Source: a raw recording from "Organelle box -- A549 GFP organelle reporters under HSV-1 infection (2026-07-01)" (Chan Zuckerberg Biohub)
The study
Live human A549 lung adenocarcinoma cells, each well carrying one GFP-tagged organelle marker, were left uninfected or infected with mCherry-tagged herpes simplex virus 1 (HSV-1) at MOI 3 and imaged every 3 h on a spinning-disk confocal. With this marker there are 9 uninfected fields (well A6) and 16 infected fields (well B6).

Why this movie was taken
It is one uninfected control field from well A6, for comparison with infected fields; it was not chosen for any event. Top left: GFP-tagged CLTA, a marker for clathrin-coated vesicles (maximum projection, which may not span the cells' whole depth). Top right: label-free phase, one plane. Bottom left: the virus's mCherry channel, one plane; no virus was added to this well. Bottom right: Hoechst (DNA), one plane. Scale 0.351 µm per pixel. Seven frames, at 0, 3, 6, 9, 12, 15 and 18 h after virus was added to the infected wells. Cells can move, divide or detach unseen between frames. Fluorescence is shown with gamma 0.7 and fixed contrast; the brightest parts can saturate. Bleaching, drift and focus are uncorrected. Fields of one well may overlap and are not independent replicates.

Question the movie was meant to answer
Without virus, do the CLTA signal, the cells and their nuclei change over 18 h, and if so how?

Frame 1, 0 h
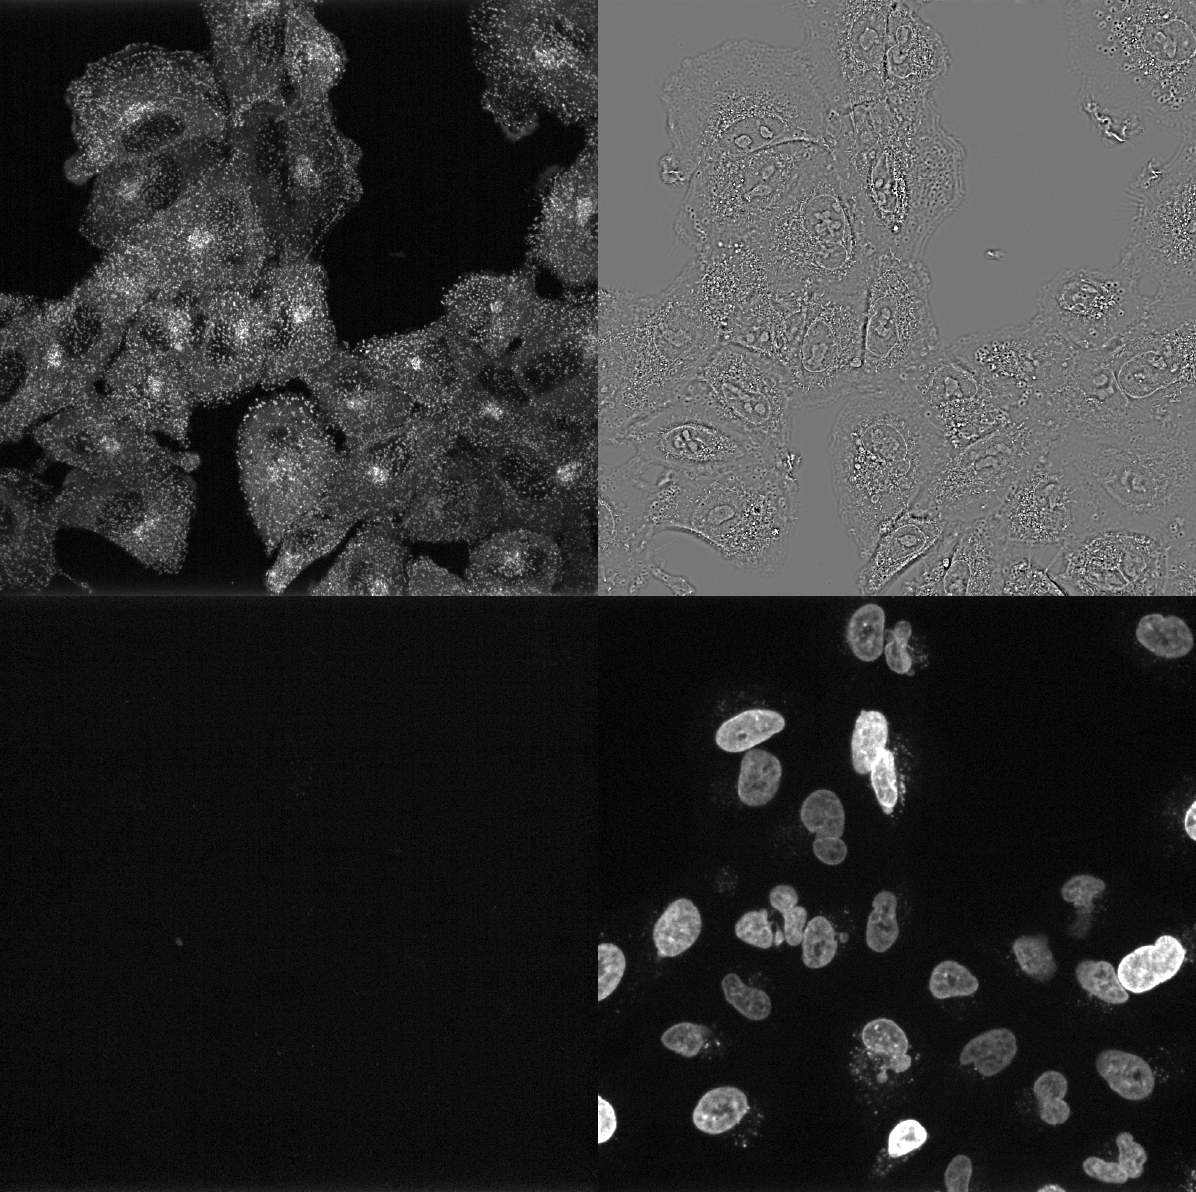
These A549 lung epithelial cells are in steady interphase traffic, sorting cargo through clathrin coats at two main sites. CLTA is a clathrin light chain; with heavy chains it forms the triskelions that assemble into cages around budding vesicles. Coats at the plasma membrane typically form and shed within a minute or so, so puncta seen 3 h apart are different structures, and only their overall pattern can be followed. Here CLTA marks scattered puncta across each cell, probably coated pits and endosomal coats, plus a dense cluster beside most nuclei, the expected place for the trans-Golgi network and recycling endosomes. The diffuse haze is probably unassembled cytosolic clathrin.

The cells form a spread, incomplete sheet with open space to migrate and divide into. Nucleoli are visible in phase, and no clear mitotic figure is present. Several nuclei are lobed or accompanied by small DNA bodies resembling micronuclei, so nuclear irregularity exists here without virus. Hoechst brightness varies widely, reflecting DNA content, compaction or dye uptake; faint specks around some nuclei could be dye in lysosomes or cytoplasmic DNA. The mCherry channel is essentially empty, as expected. The series tests how much this organization drifts through growth, crowding and imaging alone.

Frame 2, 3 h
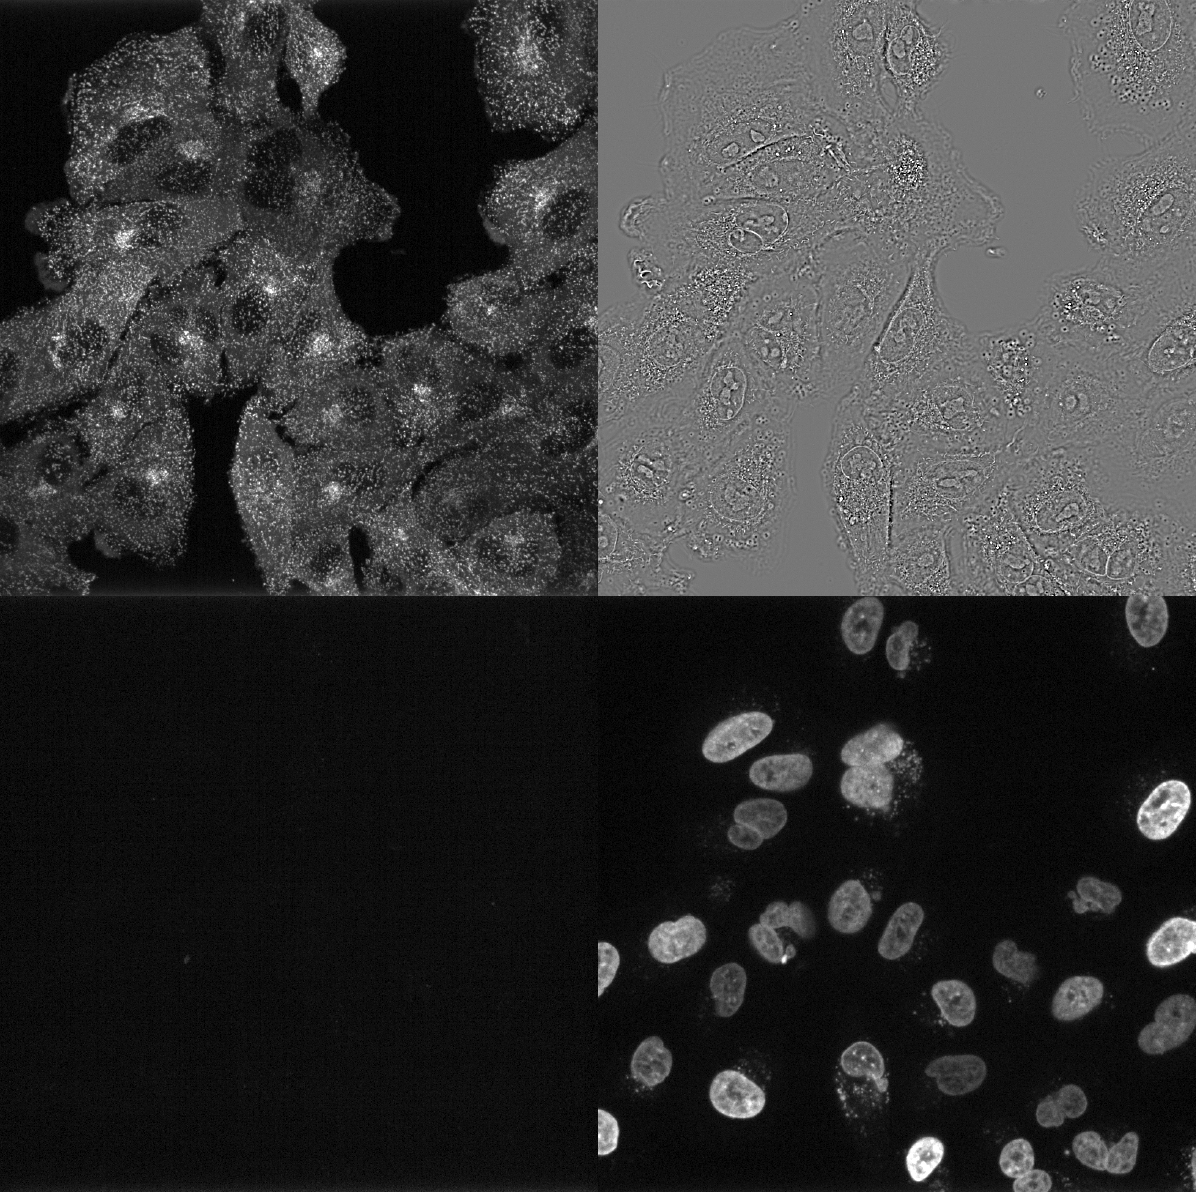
The cells are migrating and spreading into the open space while keeping their clathrin organization. Around the large upper gap, a cell in the central group pushes out a broad protrusion, and cells on the opposite bank extend toward it, so the gap narrows. This probably reflects actin-driven lamellipodia at free edges. CLTA still marks scattered puncta and a juxtanuclear cluster in most cells, suggesting that coat assembly and perinuclear sorting continue as cells reshape.

Nuclei shift and reorient with their cells. The bright, narrow pair in the central upper group becomes broader and dimmer, which would fit flattening as that cell spreads. Its outline grows only by about a fifth, however, while its single-plane Hoechst signal falls by more than 40%, so spreading over a larger area cannot be the whole cause; lost height or a shifted focal plane probably contributes. A deeply lobed nucleus nearby keeps its constriction as it turns, so this irregularity lasts for hours without virus. Perinuclear Hoechst specks also persist. No mitotic figure is visible, and mCherry remains essentially empty.

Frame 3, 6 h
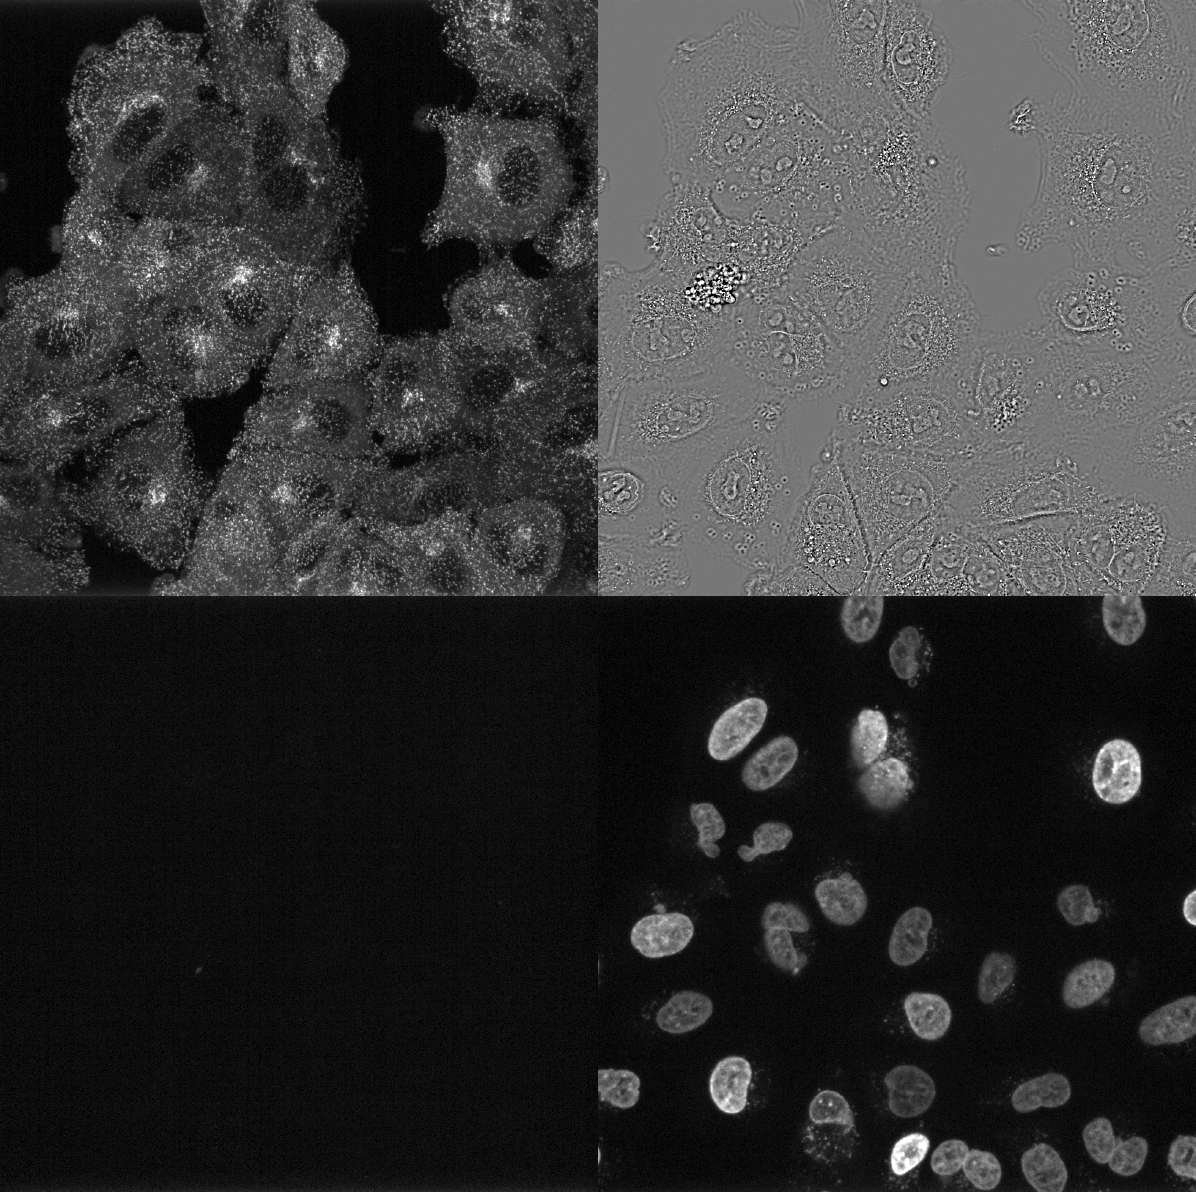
One cell has probably divided since 3 h. Where a single deeply lobed nucleus lay at the edge of the group, two similar-sized nuclei now sit apart, each with a narrow DNA tail pointing toward the other. Mitosis itself was missed, but paired tails would fit chromatin that lagged or bridged during segregation; simple separation of the old lobes is less likely, since those were unequal. The lobed nucleus therefore may have belonged to a cell still able to cycle.

Migration is not one-way. The broad protrusion from the central group has pulled back, while the cell opposite has moved into the gap with concave edges and drawn-out corners, suggesting tension between adhesions. Below, cells close much of the narrow channel. CLTA keeps its puncta and juxtanuclear clusters through this reshaping.

Beside the presumed daughters, a granule-rich patch that lay flat in the sheet at 0 and 3 h has drawn together into a compact, strongly refractile body. It had the same faint Hoechst specks and no resolved nucleus at 0 and 3 h, so it is probably a cell fragment, or a dying cell whose nucleus lies outside this plane, now rounding up. mCherry remains essentially empty.

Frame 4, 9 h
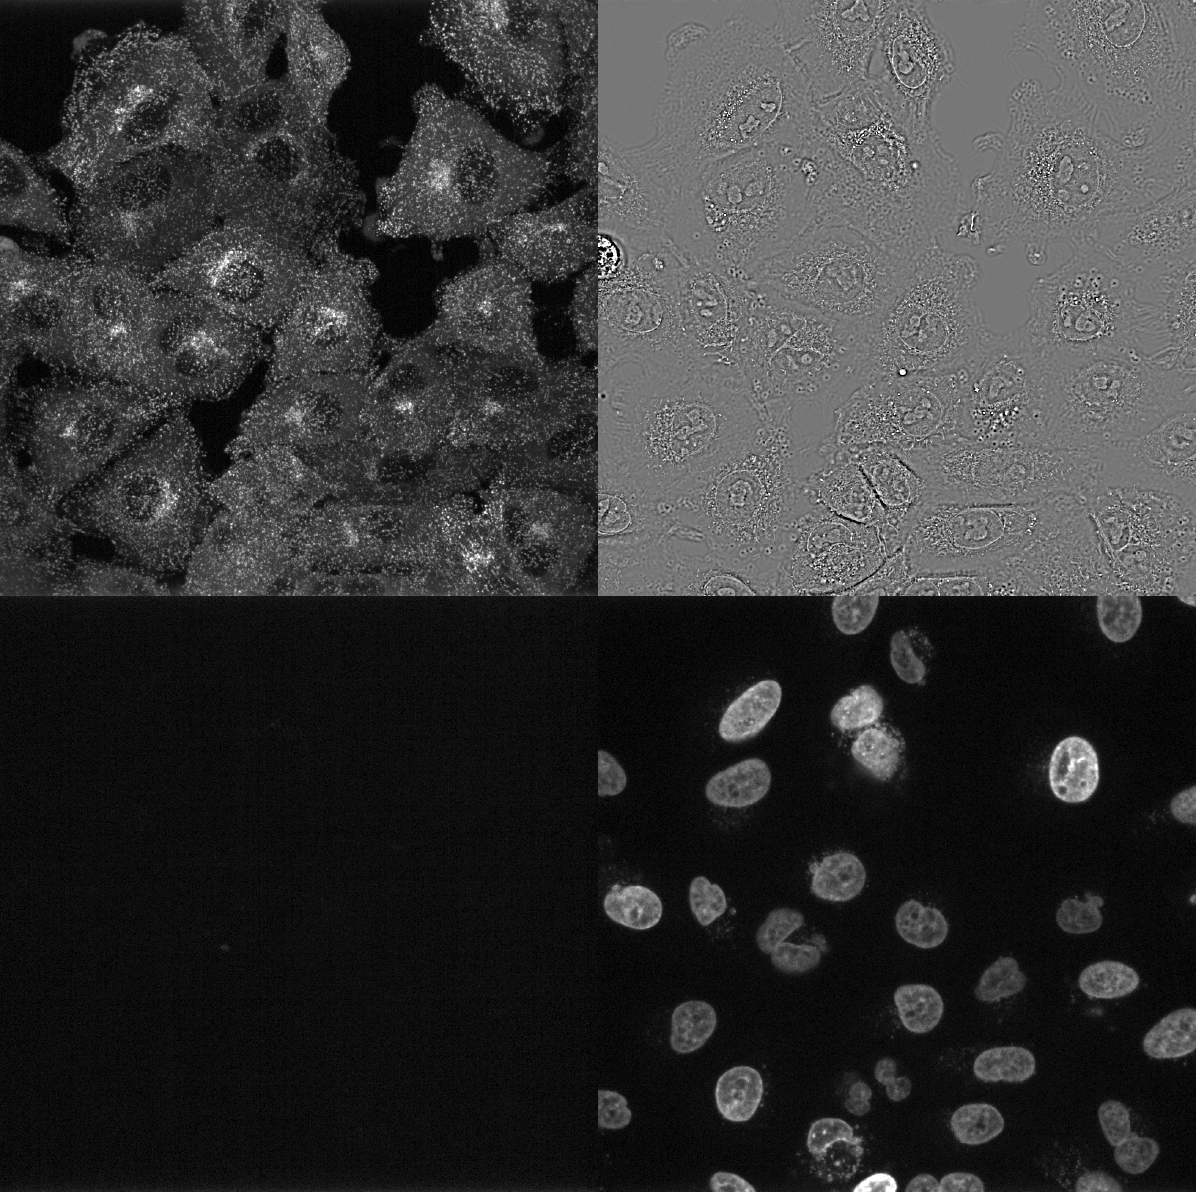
A second cell has probably divided, in the crowded lower part of the sheet. A spread cell with one broad, dim nucleus at 6 h is replaced by two small adjoining cells separated by a sharp phase boundary, each with small, clustered nuclear lobes. Mitosis was again missed. The lobes could be nuclei still reforming or, if they persist, lasting segregation errors. Of the earlier presumed daughters, I can match only one small nucleus, now without an obvious tail, so that division remains unconfirmed. The granular body beside them has left its place and has probably detached or drifted away.

Migration continues: the cell across the upper gap carries its nucleus about 15 µm and its front more than 20 µm forward, the front drawn to a corner. Another cell enters from the left.

The irregular nucleus in mid-sheet, which looked like separate bodies with small fragments at 0 h, now forms a V. The dense CLTA cluster has lain between its parts since 0 h and now fills the cleft. The cell may hold one deeply lobed nucleus or two touching ones; centrosome-anchored Golgi and microtubules might be shaping it. Elsewhere CLTA keeps its puncta and juxtanuclear clusters, and mCherry remains essentially empty.

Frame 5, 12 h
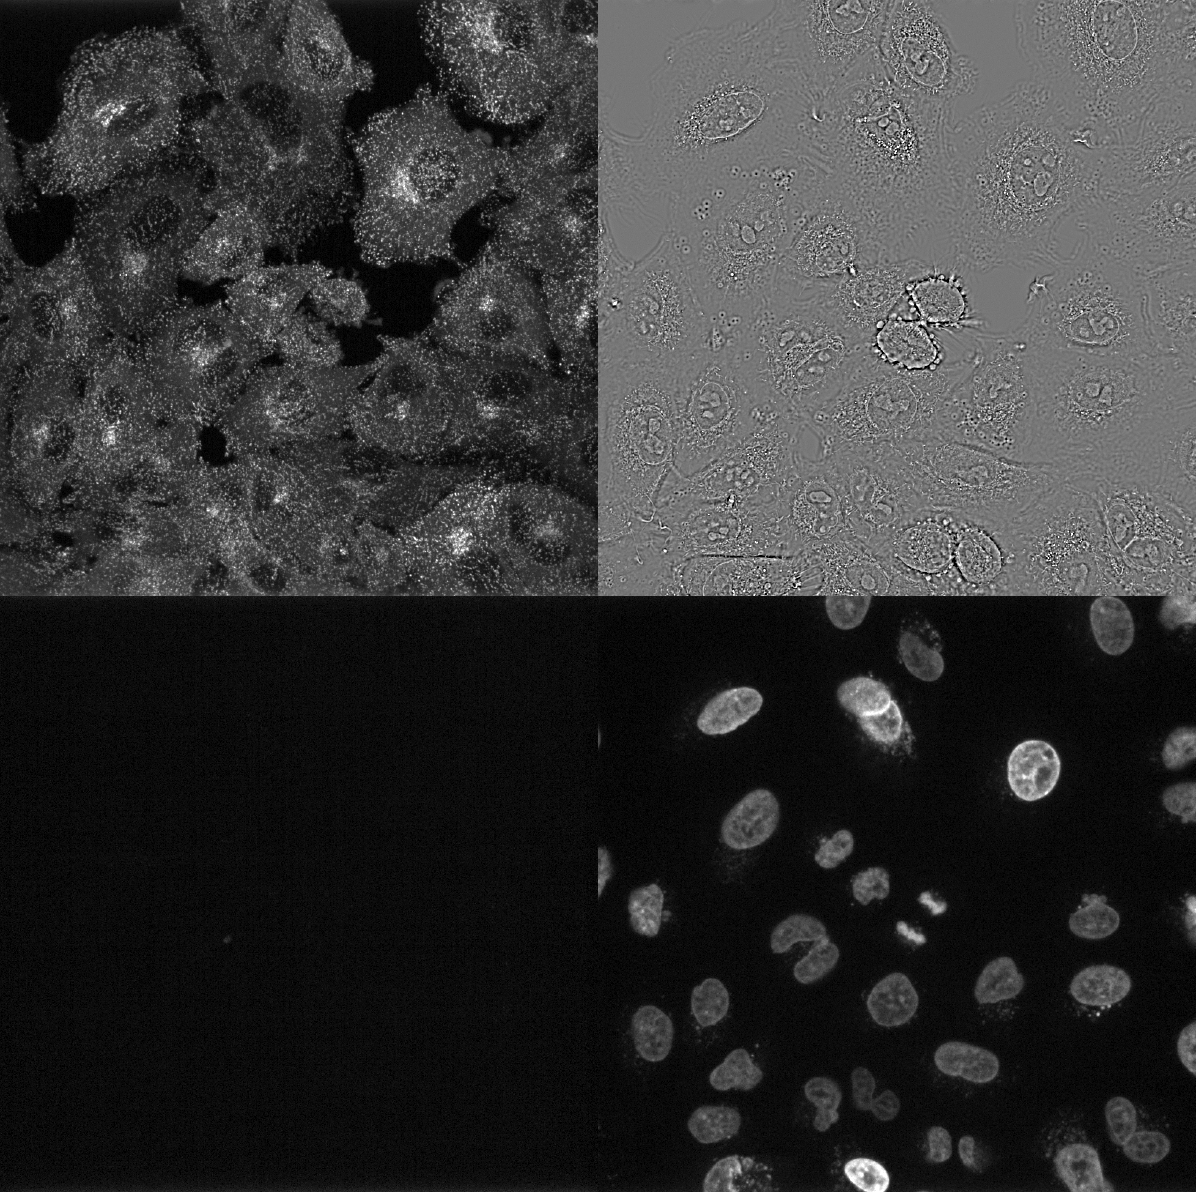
The sheet is proliferating, and mitosis is now caught directly. In a cell that had one interphase nucleus at 9 h, chromosomes have separated into two compact, parallel plates about 14 µm apart. Its two rounded halves in phase indicate late anaphase or telophase with cytokinesis under way. No bridge is resolved between the plates. Thin phase-visible extensions may be retraction fibers. CLTA remains punctate there without an obvious juxtanuclear cluster, fitting mitotic Golgi dispersal seen in other cells.

Two further divisions probably occurred. Beside this cell, two small, irregular nuclei replace one larger nucleus, and its dense CLTA cluster gives way to weaker clusters in two small cells. Low in the sheet, a rounded pair with small nuclei replaces another cell.

The presumed daughters from 9 h have spread and their nuclei enlarged, but stay lobed, favoring lasting misshaping over unfinished reassembly. The V-shaped nucleus also persists. The large cell across the gap has carried its nucleus another 14 µm forward. mCherry remains essentially empty.

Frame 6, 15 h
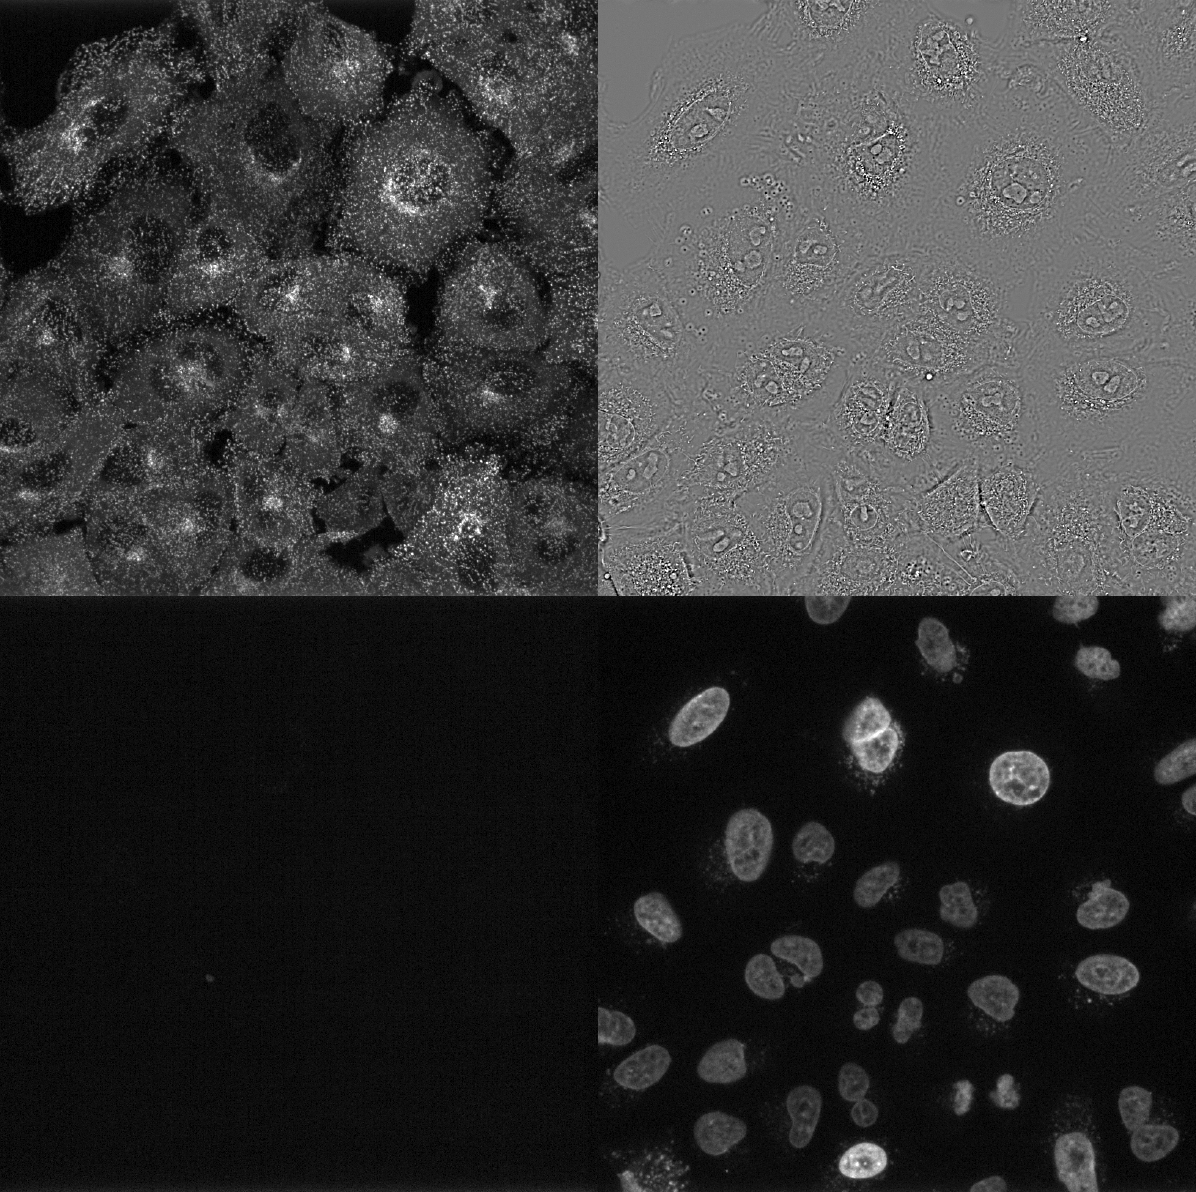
The sheet keeps proliferating, and the division caught at 12 h finishes. Its two plates have become separate interphase nuclei with nucleoli, in two respread cells, and each has regained a juxtanuclear CLTA cluster. Chromatin decondensation and Golgi reassembly therefore fit within 3 h, consistent with mitotic dispersal having been temporary.

Further divisions probably occurred. At the upper right, two small nuclei replace one large oval; a dense phase dot between the cells could be a midbody. In mid-sheet, two adjoining cells replace one round nucleus, and one has two nuclear lobes or separate bodies, suggesting missegregation. Lower down, two compact, clumpy nuclei without clear nucleoli or CLTA clusters lie on either side of where one elongated nucleus sat at 12 h. Both cells are as CLTA-poor as that cell was, so they are probably its new daughters. The brighter 12 h pair below is no longer in its place, and a gap has opened there.

One presumed daughter from 9 h still has a two-part nucleus. The V-shaped nucleus again appears as two lobes and a fragment around its CLTA cluster, much as at 0 h, though a link outside this plane may remain. The large migrating cell has mostly stopped advancing and spread, nearly closing the gap. mCherry remains essentially empty.

